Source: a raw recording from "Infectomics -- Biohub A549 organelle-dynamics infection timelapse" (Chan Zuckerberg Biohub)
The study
Live A549 human lung adenocarcinoma cells carrying a fluorescent organelle reporter and a viral-infection sensor are filmed by light-sheet fluorescence and label-free microscopy, with or without flavivirus. With this marker, six fields are uninfected and six have Zika virus at MOI 5.

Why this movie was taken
It is one of the uninfected control fields (no virus or vehicle added), for comparison with the Zika wells; it was not chosen for any event. Fields of one well can overlap. Top: G3BP1 (green; cytosolic, gathers in stress granules) and the mCherry infection sensor (magenta). From general knowledge, not the record, such sensors are anchored in the endoplasmic reticulum and move into the nucleus once cut by the viral protease. Bottom: label-free phase of the same field, one plane. 66 frames, 30 min apart, from 3.5 to 36 h after the other wells of the plate were infected; 0.186 µm per pixel. Fluorescence is a projection that may not span the cells' whole depth, at fixed contrast with gamma 0.7; the brightest parts can saturate. Bleaching, drift and focus are uncorrected.

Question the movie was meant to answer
Without virus, how do the cells, the G3BP1 signal and the sensor signal look, and do they change over this period?

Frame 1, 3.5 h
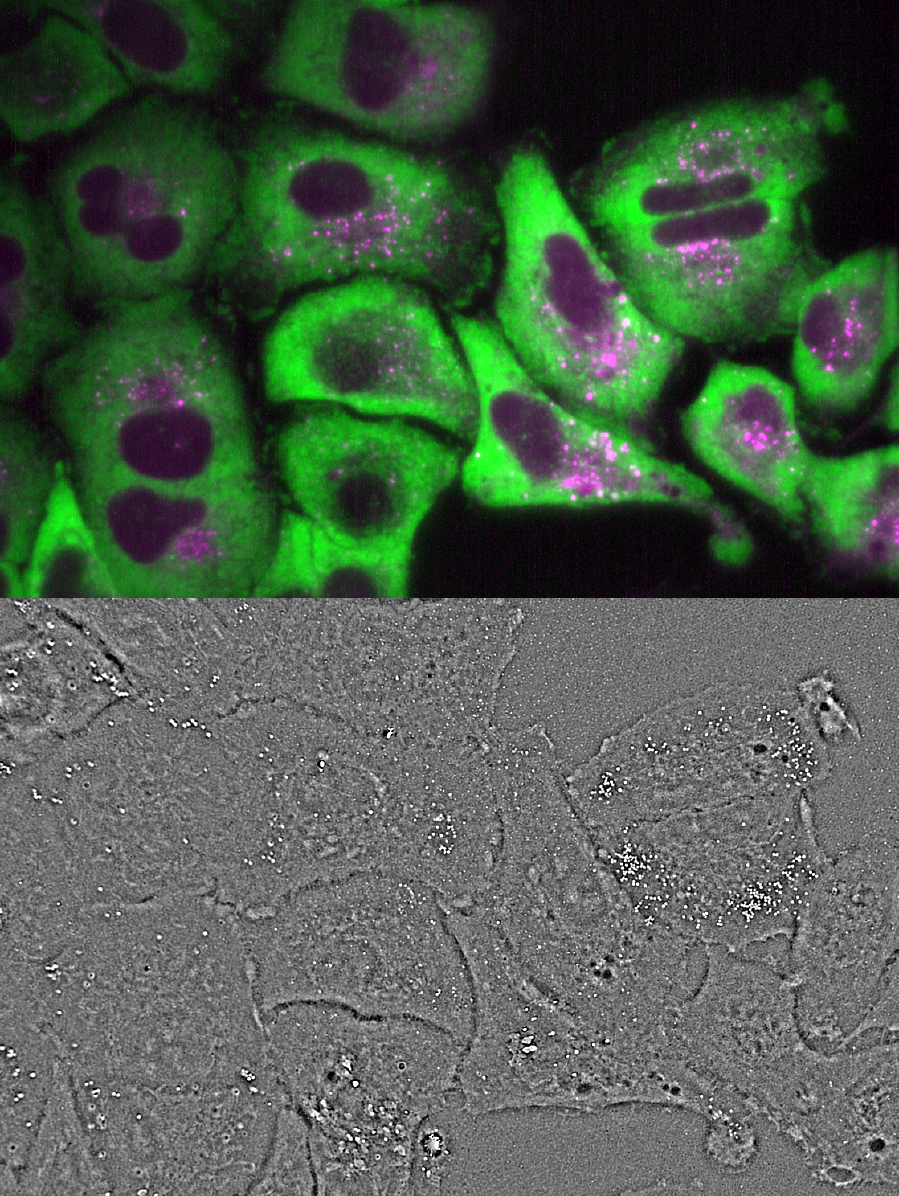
These A549 cells are lung adenocarcinoma epithelium, growing as a patchy sheet beside open substrate. G3BP1 is an RNA-binding protein that stays dispersed in unstressed cytosol; when translation initiation stalls and untranslated mRNA accumulates, it condenses with that mRNA into stress granules. The sensor should stay tethered to ER until a flavivirus protease cuts it and frees mCherry to enter the nucleus. With no virus here, the movie tests how stable both readouts are through ordinary growth, movement and imaging.

At this point the cells look unstressed: G3BP1 fills the cytoplasm, is excluded from nuclei and forms no clear granules, though its level varies from cell to cell. Nuclei hold only a faint sensor signal, so there is no sign of cleavage. In the strongest expressers a weak sensor haze peaks as a rim around the nucleus, as expected for ER and nuclear envelope. Brighter sensor puncta cluster beside the nucleus; probably these are lysosomes, where red fluorescent proteins such as mCherry keep fluorescing (PMC3931630), or Golgi-area vesicles.

Two elongated nuclei lie parallel, with puncta mostly on their outer sides and a faint phase line between them, suggesting recently divided sisters, although a binucleate cell is possible. Elsewhere, paired and lobed nuclei hint at binucleate or multinucleate cells. One cell extends a thin, bulb-tipped process onto bare substrate, perhaps a retracting tail.

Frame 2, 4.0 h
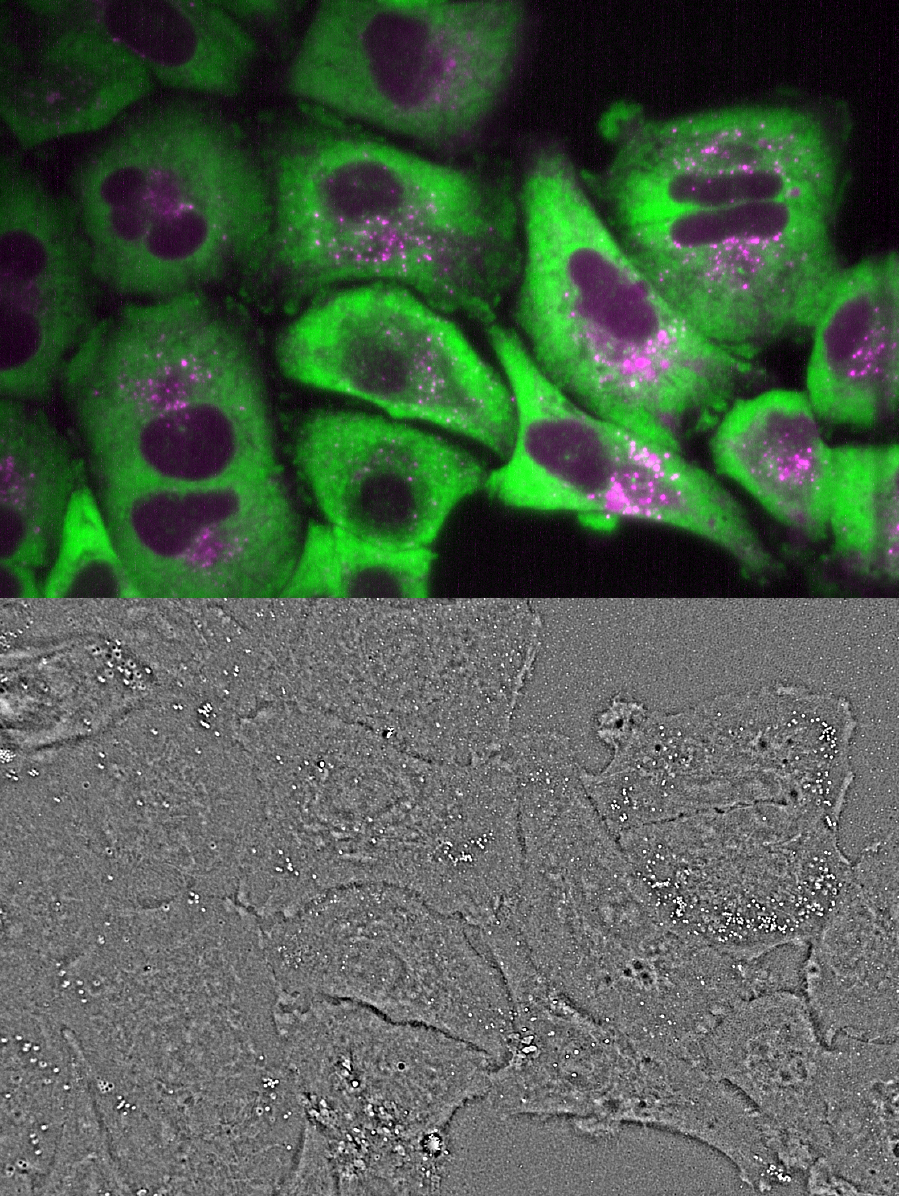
The cells are remodelling their edges while both readouts stay at baseline. The wedge-shaped cell beside the open substrate has filled out its process: the narrow, bulb-tipped neck is now a broad arm rich in G3BP1, and a small lobe has emerged on its free edge. Cytoplasm has probably flowed into a protrusion supported by new actin and adhesion, so my earlier idea of a retracting tail looks wrong. The parallel-nuclei pair has also lost its knob at one corner and now has one at the opposite corner. The phase line between its nuclei persists and is clearer, which favours two closely apposed sisters.

In the wedge-shaped cell, sensor puncta have drawn into a tighter juxtanuclear group around a G3BP1-poor patch. That fits vesicles moving along microtubules toward the centrosome, though focus could contribute. Nuclei remain only faintly labelled by the sensor, and G3BP1 is still dispersed, so the cells reshape without visible stress granules or evidence of sensor cleavage.

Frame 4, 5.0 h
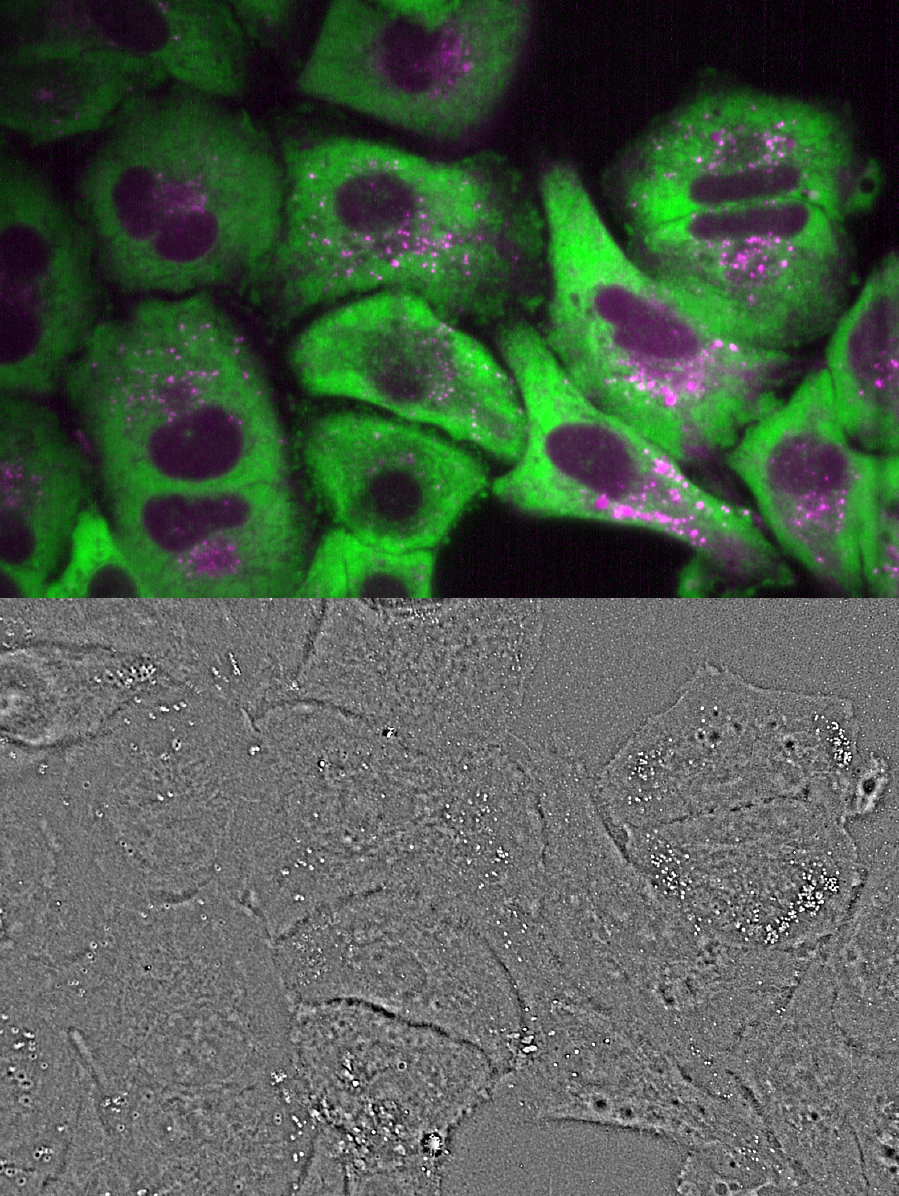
The cells are spreading into gaps, and vesicle positions follow their changing shapes. The small, rounded cell beside the wedge-shaped cell first pushes a pointed apex between its neighbours, then broadens into a polygon. This probably reflects actin-driven protrusion, with new adhesions securing the advance. Another cell's thin margin enters the open substrate below.

The wedge cell has withdrawn its free-edge lobe, so that lobe was a transient protrusion. Its sensor puncta have moved out of the juxtanuclear cluster and now string along the lengthening arm, as expected for organelles travelling both ways on microtubules. The gathering at 4.0 h was therefore not lasting consolidation.

The parallel-nuclei pair now shows fine G3BP1-poor seams flanking the nuclei, aligned with the phase boundary, strengthening the case for two sisters. Its knob, now hollow, appears successively around the outer edge, suggesting a roaming bleb or ruffle, though an attached fragment is possible. G3BP1 remains dispersed and nuclear sensor faint, so this remodelling engages neither readout.

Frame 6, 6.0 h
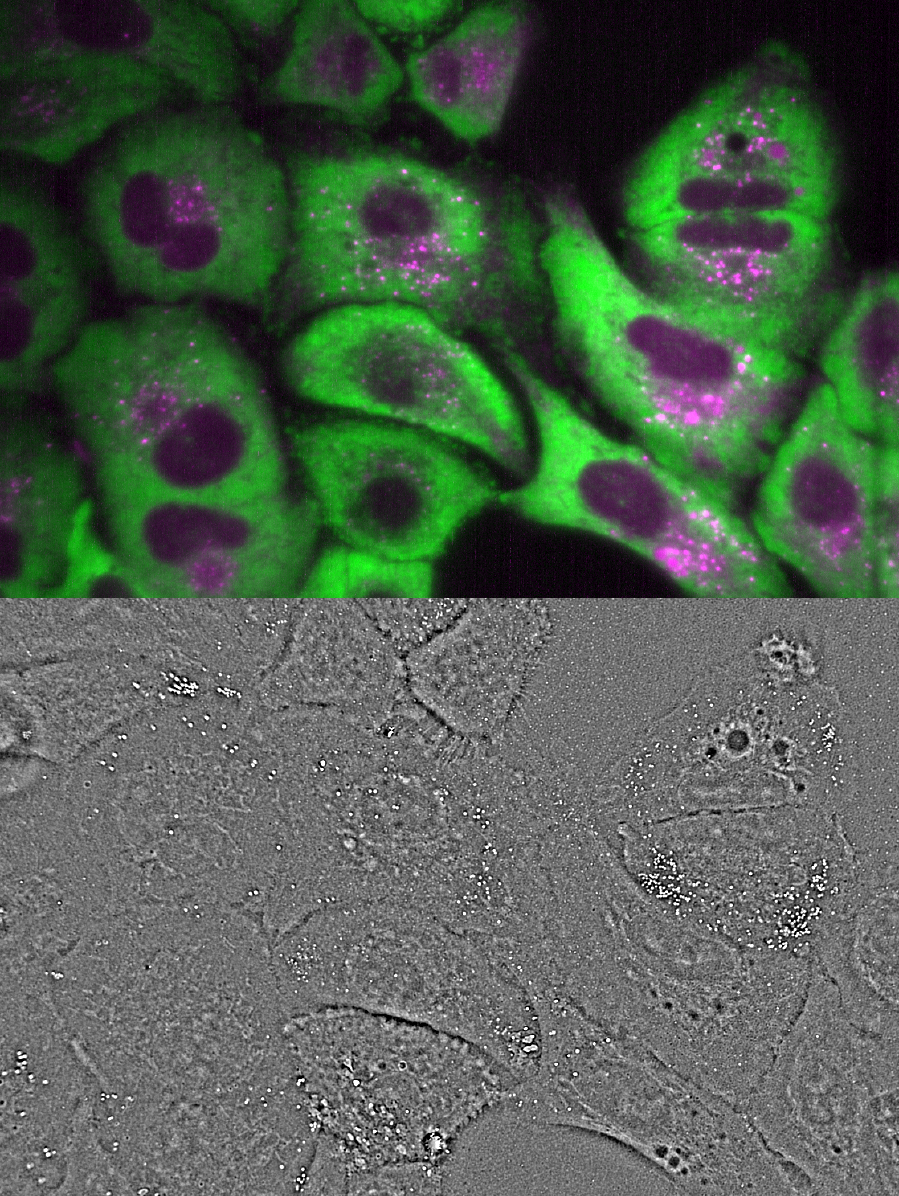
The cell above, at the edge of the open substrate, has divided. At 5.0 h it was flat with one nucleus; half an hour later two rounded bodies met at a narrow waist, ringed by fine processes, probably retraction fibres, which fits late cytokinesis. By 6.0 h both daughters have flattened into smaller, angular cells with their own nuclei, side by side. Rounding and chromosome segregation fell between frames. G3BP1 looked dim in the rounded pair and recovered on respreading, probably because they rose out of the imaged depth. Mitosis opens the nuclear envelope, so sensor signal over the new nuclei is weak evidence of cleavage.

In the parallel-nuclei pair, the outer sister pushes toward open substrate, its knob now at the apex, and gains round vacuoles that exclude G3BP1. Fluid engulfed by ruffles (macropinocytosis) is a possible source. The wedge cell's puncta spread from their line, then regroup beside the nucleus. G3BP1 still forms no clear granules.

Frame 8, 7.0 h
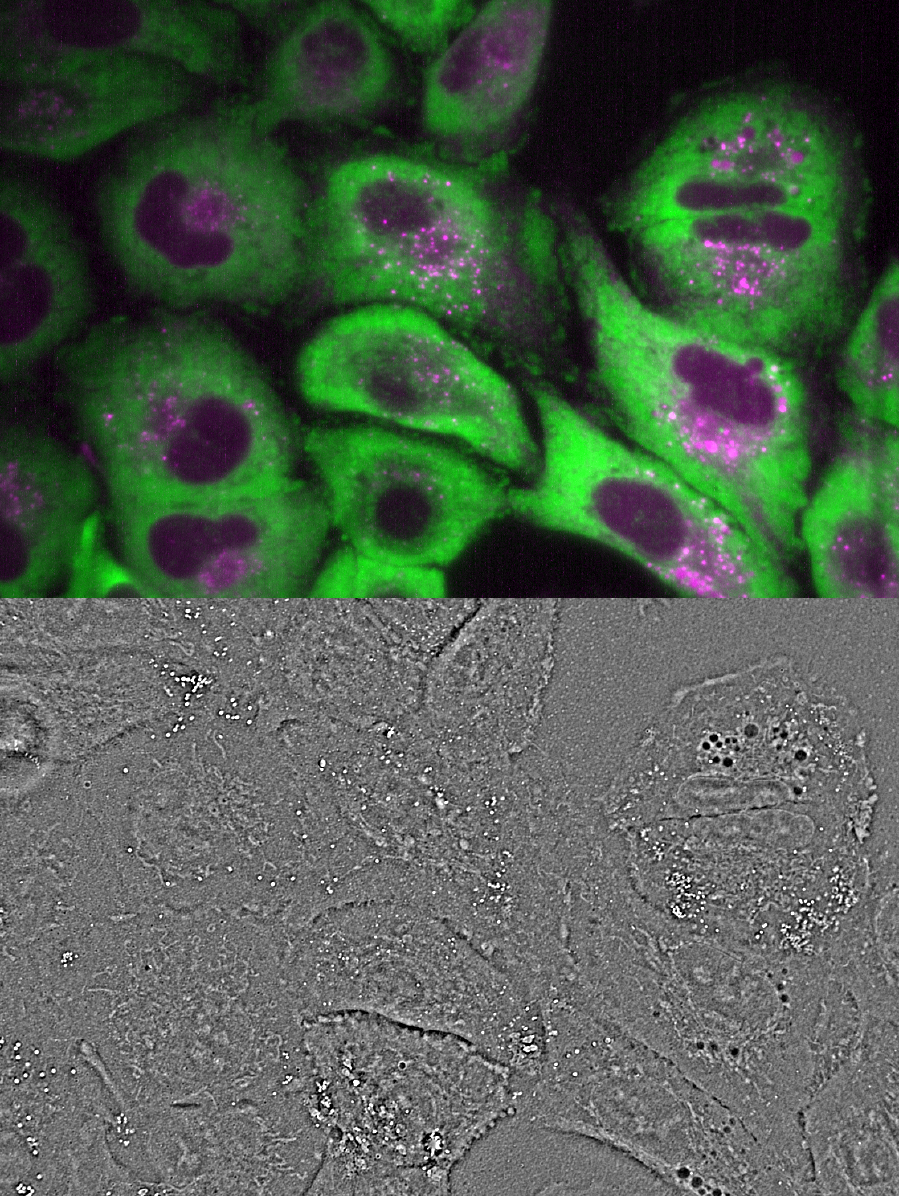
Several nuclei are changing shape as the cytoplasm around them is reorganised. In the cell just below the parallel-nuclei pair, the nucleus is smooth at 6.0 h, notched by 6.5 h, then lobed with a small round bud at 7.0 h. The cell's arm thins behind it as nucleus and puncta shift the opposite way, so cytoskeletal pulling or squeezing probably deforms a pliable envelope; a micronucleus lying alongside could also explain the bud. In the broad cell at the far side, two nuclear profiles now read as one horseshoe wrapped around the sensor puncta. I earlier suggested binucleate cells; here a single nucleus indented by the centrosome–Golgi region fits better, although overlap remains possible.

The outer sister has spread its knob into a broad, thin margin, favouring a ruffle over an attached fragment. Its large vacuole gives way to many smaller ones, perhaps macropinosomes shrinking and dividing. The recent daughters diverge, one rounding in outline, the other elongating. G3BP1 stays dispersed and nuclear sensor faint.

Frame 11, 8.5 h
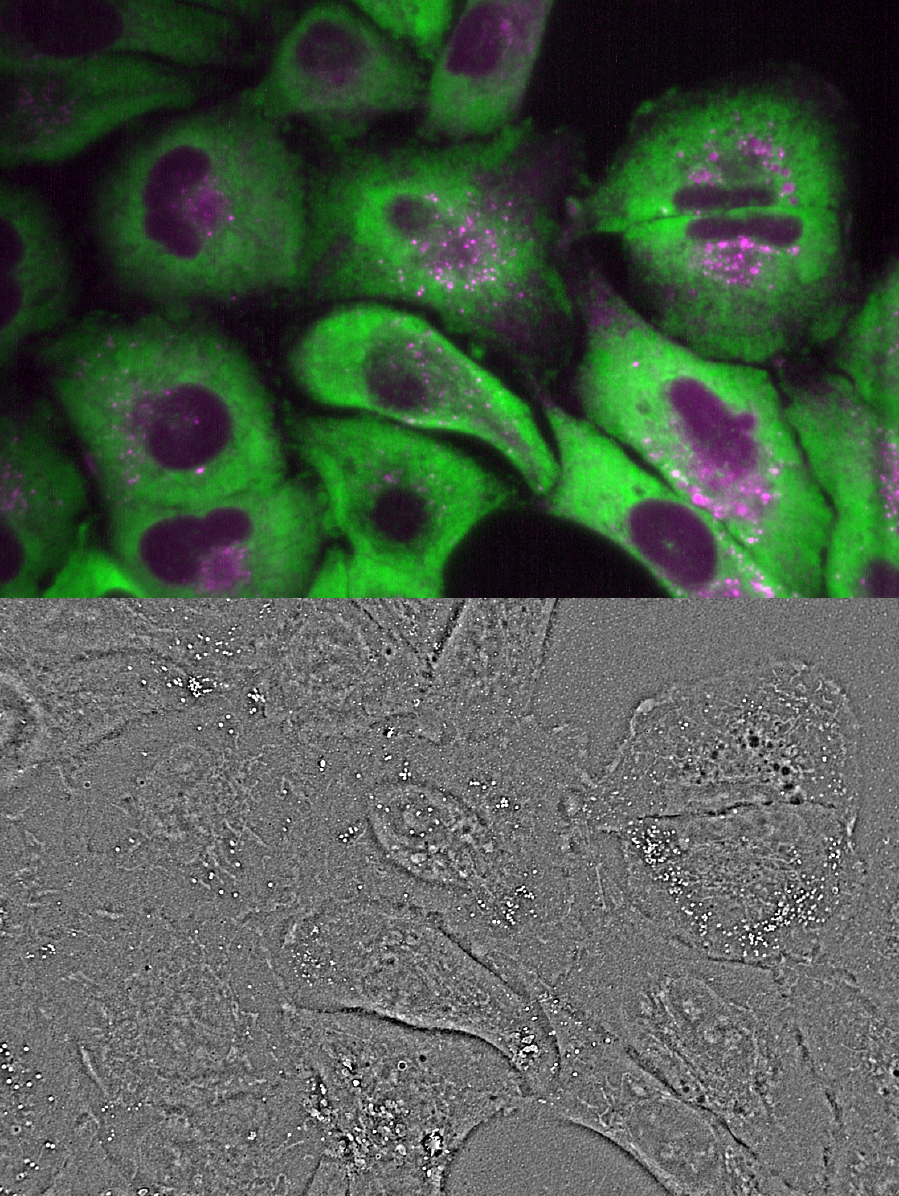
The outer sister of the parallel-nuclei pair is probably engulfing fluid at its ruffling margin. At 7.5 h a phase-ringed, G3BP1-excluding vacuole sits just inside that edge; by 8.0 h it is no longer there, and by 8.5 h the vacuoles near the nucleus are smaller, which strengthens the macropinocytosis idea. A phase boundary now crosses almost the whole pair and meets a matching notch at its pointed corner, so these are almost certainly two cells.

The cell below withdraws its arm from the gap while its lobed nucleus lengthens and turns. The bud stays on the turning nucleus, which favours an attached nuclear lobe over a loose micronucleus.

Beside it, the punctate cell spreads a thin, G3BP1-poor margin toward the pair. Its nuclear shadow shrinks while a granular oval sharpens in phase, perhaps because the nucleus and nearby organelles shift in depth. The crescent-shaped cell narrows into a tail. G3BP1 remains dispersed and the nuclear sensor faint.

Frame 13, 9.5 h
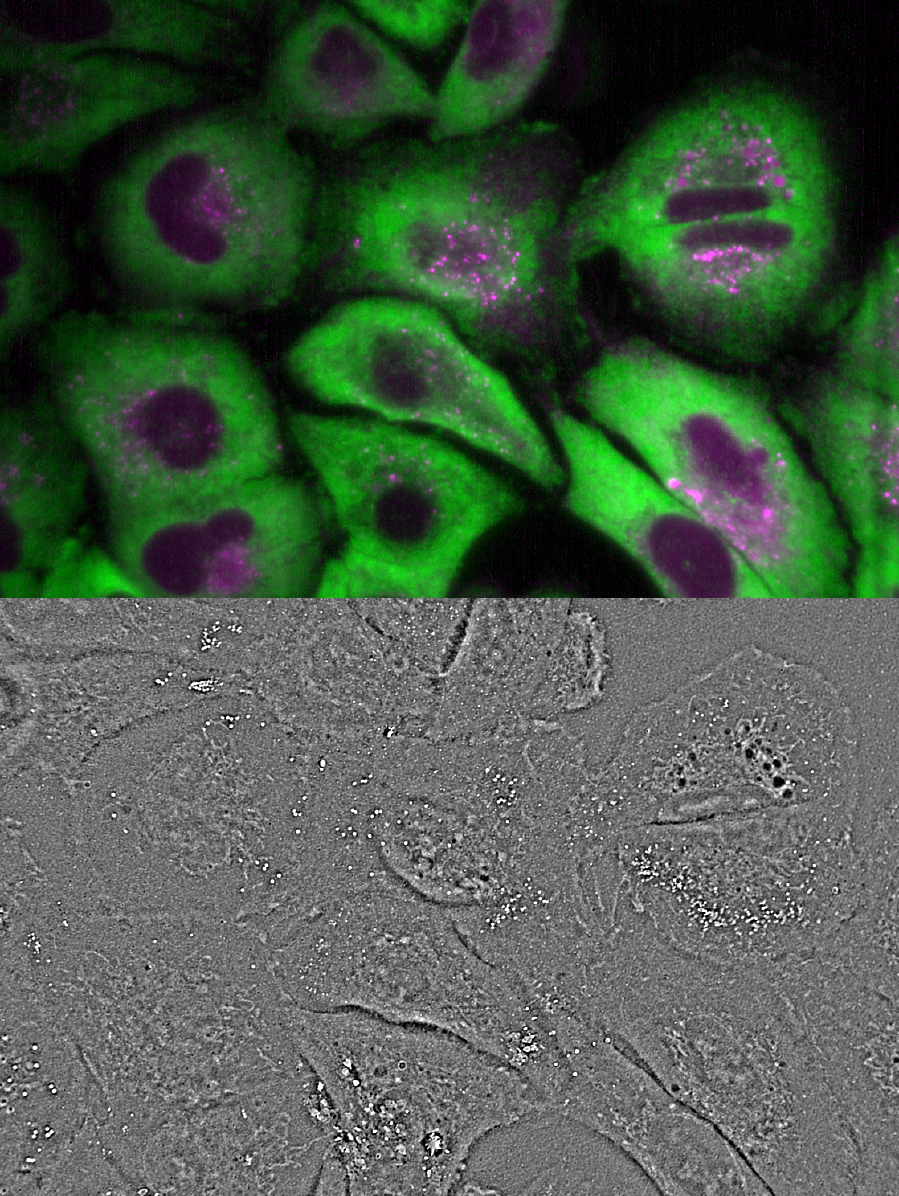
The cells are pulling in old extensions and pushing out new ones while organelles gather centrally. The cell below the sister pair withdraws its pointed arm over successive frames and ends with a blunt margin, probably through actomyosin contraction as adhesions release. Its nucleus keeps the bud. Above, the elongated cell at the open substrate, probably one of the recent daughters, puts out a thin, phase-ridged margin by 9.5 h that carries little G3BP1, as expected for an actin-rich ruffle.

In the inner sister, sensor puncta tighten against a nucleus that becomes concave there, and refractile granules, perhaps lipid droplets, leave the outer rim for a juxtanuclear band; inward microtubule transport is likely. The outer sister's vacuoles enlarge and cluster, so their shrinkage at 8.5 h was not lasting; fusion is possible. The punctate cell's puncta also collect over its granular oval.

G3BP1 forms no clear granules and the sensor shows no convincing nuclear shift.

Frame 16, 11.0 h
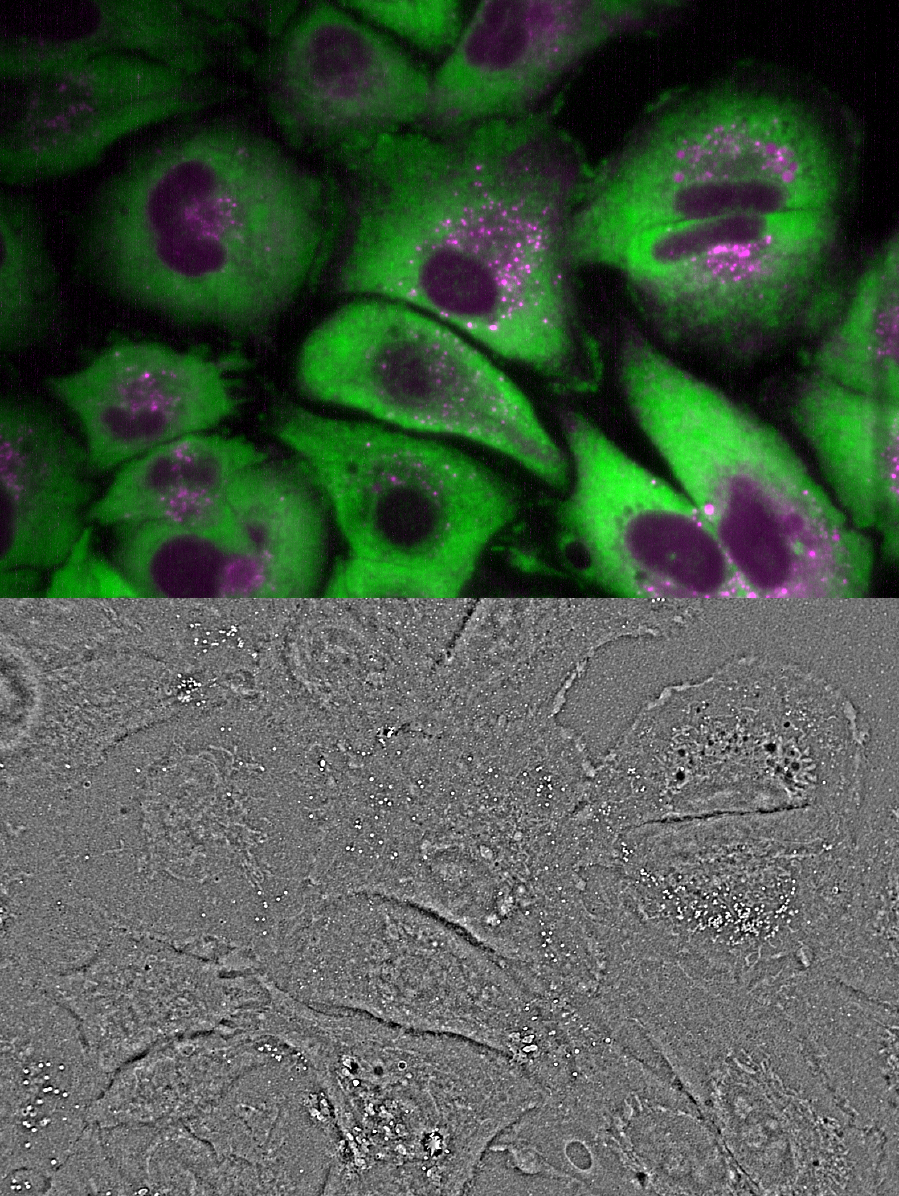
The flat cell beside the horseshoe-nucleus cell has gone through mitosis within an hour. At 10.0 h it is still spread with a round nucleus; by 10.5 h it is a small ball, tethered by radiating retraction fibres. G3BP1 fills the ball without a nuclear shadow, as expected once the envelope has broken down. By 11.0 h two daughters are respreading, with lobed nuclei near their shared boundary and sensor puncta on the outer sides, probably gathered near the former spindle poles. The parallel-nuclei pair has the same arrangement, which supports its being sisters.

In the punctate cell, the nucleus re-emerges as a sharp oval and the puncta move to its side, supporting the earlier depth-shift idea. The cell below the pair regrows a tapered arm while its nucleus moves rearward and rounds up, so the blunt margin at 9.5 h was temporary. G3BP1 stays granule-free through division, and the sensor shows no clear nuclear accumulation.

